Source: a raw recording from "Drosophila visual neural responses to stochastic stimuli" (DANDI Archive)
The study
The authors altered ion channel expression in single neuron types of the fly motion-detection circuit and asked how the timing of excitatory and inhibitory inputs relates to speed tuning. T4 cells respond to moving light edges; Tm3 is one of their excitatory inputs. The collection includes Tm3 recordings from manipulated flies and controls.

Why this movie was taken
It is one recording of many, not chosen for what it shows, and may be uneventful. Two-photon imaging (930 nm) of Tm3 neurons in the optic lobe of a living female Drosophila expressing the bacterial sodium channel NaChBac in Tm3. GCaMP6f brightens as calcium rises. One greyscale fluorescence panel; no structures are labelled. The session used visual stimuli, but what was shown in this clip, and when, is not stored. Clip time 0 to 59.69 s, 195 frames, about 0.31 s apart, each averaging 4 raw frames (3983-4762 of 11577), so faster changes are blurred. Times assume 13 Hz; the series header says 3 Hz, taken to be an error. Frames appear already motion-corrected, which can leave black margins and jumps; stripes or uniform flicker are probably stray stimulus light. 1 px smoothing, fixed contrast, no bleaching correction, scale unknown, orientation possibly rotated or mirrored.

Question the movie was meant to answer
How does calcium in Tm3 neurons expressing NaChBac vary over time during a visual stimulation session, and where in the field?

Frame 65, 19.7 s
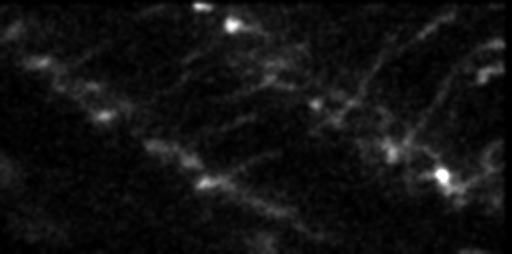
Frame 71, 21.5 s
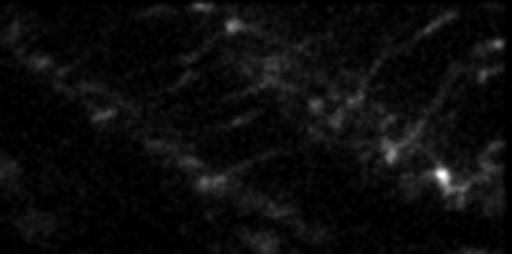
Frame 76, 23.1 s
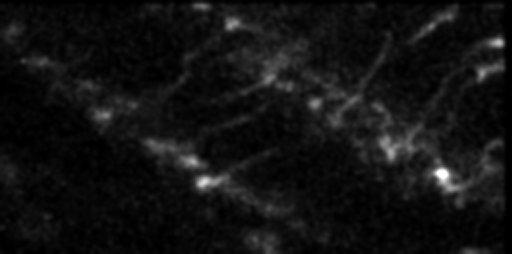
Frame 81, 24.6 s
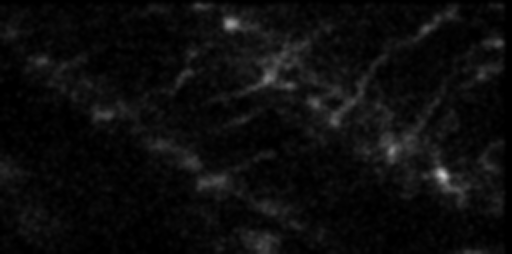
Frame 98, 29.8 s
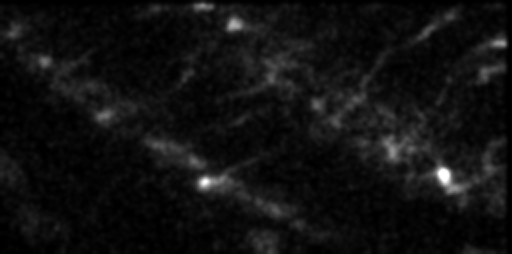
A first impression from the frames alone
Far columns flash shortly before each swelling surge, then fade as it surges. The summary calls the 10 s rhythm nearly absent here, but these arbors may follow it at a different phase. The bouton, the far terminals or both are bright at about 18.5, 28.6-28.9, 39.1, 48.0-48.6 and 58.5 s. Each flash comes roughly 0.3-1.1 s before the swelling's half-rise (19.3, 29.4, 39.4, 49.1, 59.6 s). At 18.5 s the bouton outshines the swelling, and at 39.1 s the far terminals reach their strongest level of the movie. They then fade by about the time the swelling is high (not at 19.4-19.7 s, when they brighten again first). Both bands take part, so this looks like columns rather than one compartment. A stimulus crossing receptive fields in sequence could do this. So could OFF-period or rebound activity cut short by surround inhibition at onset. These explanations are inference: flash times vary, depth shifts occur, and other flashes fall outside this phase.

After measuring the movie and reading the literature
Far columns' early flashes are real but irregular
At one edge of a fly's visual brain region, nerve endings briefly brightened before 4 of 6 activity surges in neighbouring columns, but 16 of their 20 flashes came at other times, so the timing link is not established.

Tests that would settle the cause cannot be run here: stimulus alignment, receptive-field mapping and the full series. What follows is one minute of one fly with six surges.

Columns near the brightest swelling switch on for about 5-6 s in every 10 s (r=0.90 between cycles). The five other flies carry the same rhythm in bright-pixel power, so a stimulus epoch is likely, though inferred.

The flashes at the opposite end are real brightenings. The bouton doubles at 18.5 s while the swelling is low, and the far terminal peaks for the clip at 39.1 s. Difference images show local patterns that vary between events. Bouton and far terminals partly rise together (r 0.47-0.67), while the far terminal is unrelated to the swelling (r=0.01). That fits columns spanning both bands, as the first reader suggested, without proving it.

A regular lead is not established. A flash comes 0.25-1.15 s before 4 of 6 surges when either structure may count, but before only 1 of 6 for the bouton and 3 of 6 for the far terminal, and 16 of 20 flashes fall elsewhere. Jittering onsets independently gives p=0.047 for the union; shifting them together gives 0.109, and an unclipped reference gives 0.125-0.139. The reader's five onsets give 0.014, but they omit the 9.1 s surge, which had no leading flash. Phase is near uniform, and the far terminal's reproducibility (p=0.054) vanishes without one flash.

Fading is weak: below median after 4 of 5 surges for the bouton and 3 of 5 for the far terminal, mostly slightly.

My preferred reading is retinotopic: far columns see another part of the stimulus. Other flies show that columns can be out of step, including 7 of 25 reproducible sites in the Mi1-driver control, although the second control has none of 40. Against it, 0 of 5 far sites here repeat from cycle to cycle. Chance is nearly as likely.

Processing could contribute. Averaging four raw frames makes 0.31 s steps, so leads of one frame are barely resolved. Clipping touches 102 swelling frames and could advance its apparent half-rise. Motion correction or depth could affect frame 61. This 60 s excerpt holds too few onsets. A single imaging plane cannot rule out depth shifts.

The nearest paper opened is PMC10256145: dynamic surrounds suppress Tm3. Only the unproven lead would be new. The source paper could not be opened.

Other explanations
1. Chance overlap of irregular flashes with onsets, picked after the fact. About 35%. For: 16 of 20 flashes fall outside the lead window; bouton 1 of 6 against 0.81 expected; common-jitter p=0.109 for union; uniform phase. Against: union independent-jitter p=0.047, and 0.014 for the reader's five; far terminal p=0.054.

2. OFF-period or rebound activity cut short by surround inhibition at onset. About 12%. For: far mean 33.2 in the swelling's low periods against 30.7 in high ones; bouton below median after 4 of 5 onsets; dynamic surrounds suppress Tm3 (PMC10256145). Against: far terminal below median in only 3 of 5, mostly slightly; bouton mean is higher in high periods (70.2 against 67.6).

3. Depth or motion artefact. About 5%. For: frame 61 shift. Against: local, event-specific patterns and ordinary shifts at other flashes. No calcium-insensitive marker exists, so this is not fully excluded.

4. NaChBac effect. Untested: one fly here, and no matched flash count in controls. Not needed, since out-of-step columns occur in the one Mi1-driver control; the other control shows none (0 of 40).

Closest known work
Nearest: PMC10256145 (opened in passages). Tm3 and Mi1 calcium responses in layer M10 are suppressed and decay faster with a dynamic surround; Tm3 falls to 24% of its static-surround peak with a moving-grating surround. Same: cell type, GCaMP6f, influence from elsewhere in the visual field. Differs: known stimuli centred on the receptive field, no channel manipulation described, no flash before a neighbour's surge. Left as new: only the possible lead (4 of 6 surges, one fly), which is not established.

PMC13211874 (opened in passages): C2 feedback shapes Mi1 ON responses and may set centre-surround organisation. Differs: Mi1; no column sequence.

PMC8371135 (opened in passages): OFF-pathway inputs with surrounds of opposite contrast preference; places Tm3 centrally on T4. Differs: other cell types.

PMC12487611 (opened; search terms had no match; abstract): NaChBac lowers Kenyon cell excitability. Differs: other neurons.

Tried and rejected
- Regular lead: bouton 1 of 6, far 3 of 6, union 4 of 6; only the union with independent jitter passes 0.05 over six onsets, besides the a check phase tests, some of which also pass (0.02-0.04) with an unmatched null.
- Rayleigh phase test: not significant. Circular shifts: not significant.
- Cycle reproducibility: strong in the swelling, absent in the bouton, borderline in the far terminal; 0 of 5 far ROIs at p<0.01.
- Suppression clearly below baseline after onset: not shown for the far terminal.
- Whole-field motion: not supported, except a possible contribution at frame 61.
- Could not be run: stimulus alignment, receptive fields, calcium-insensitive marker, the full 11577-frame series, the same test in matched ROIs of other flies.
- The sloRNAi movie's dim end (after about 52 s) was left out of its fold.

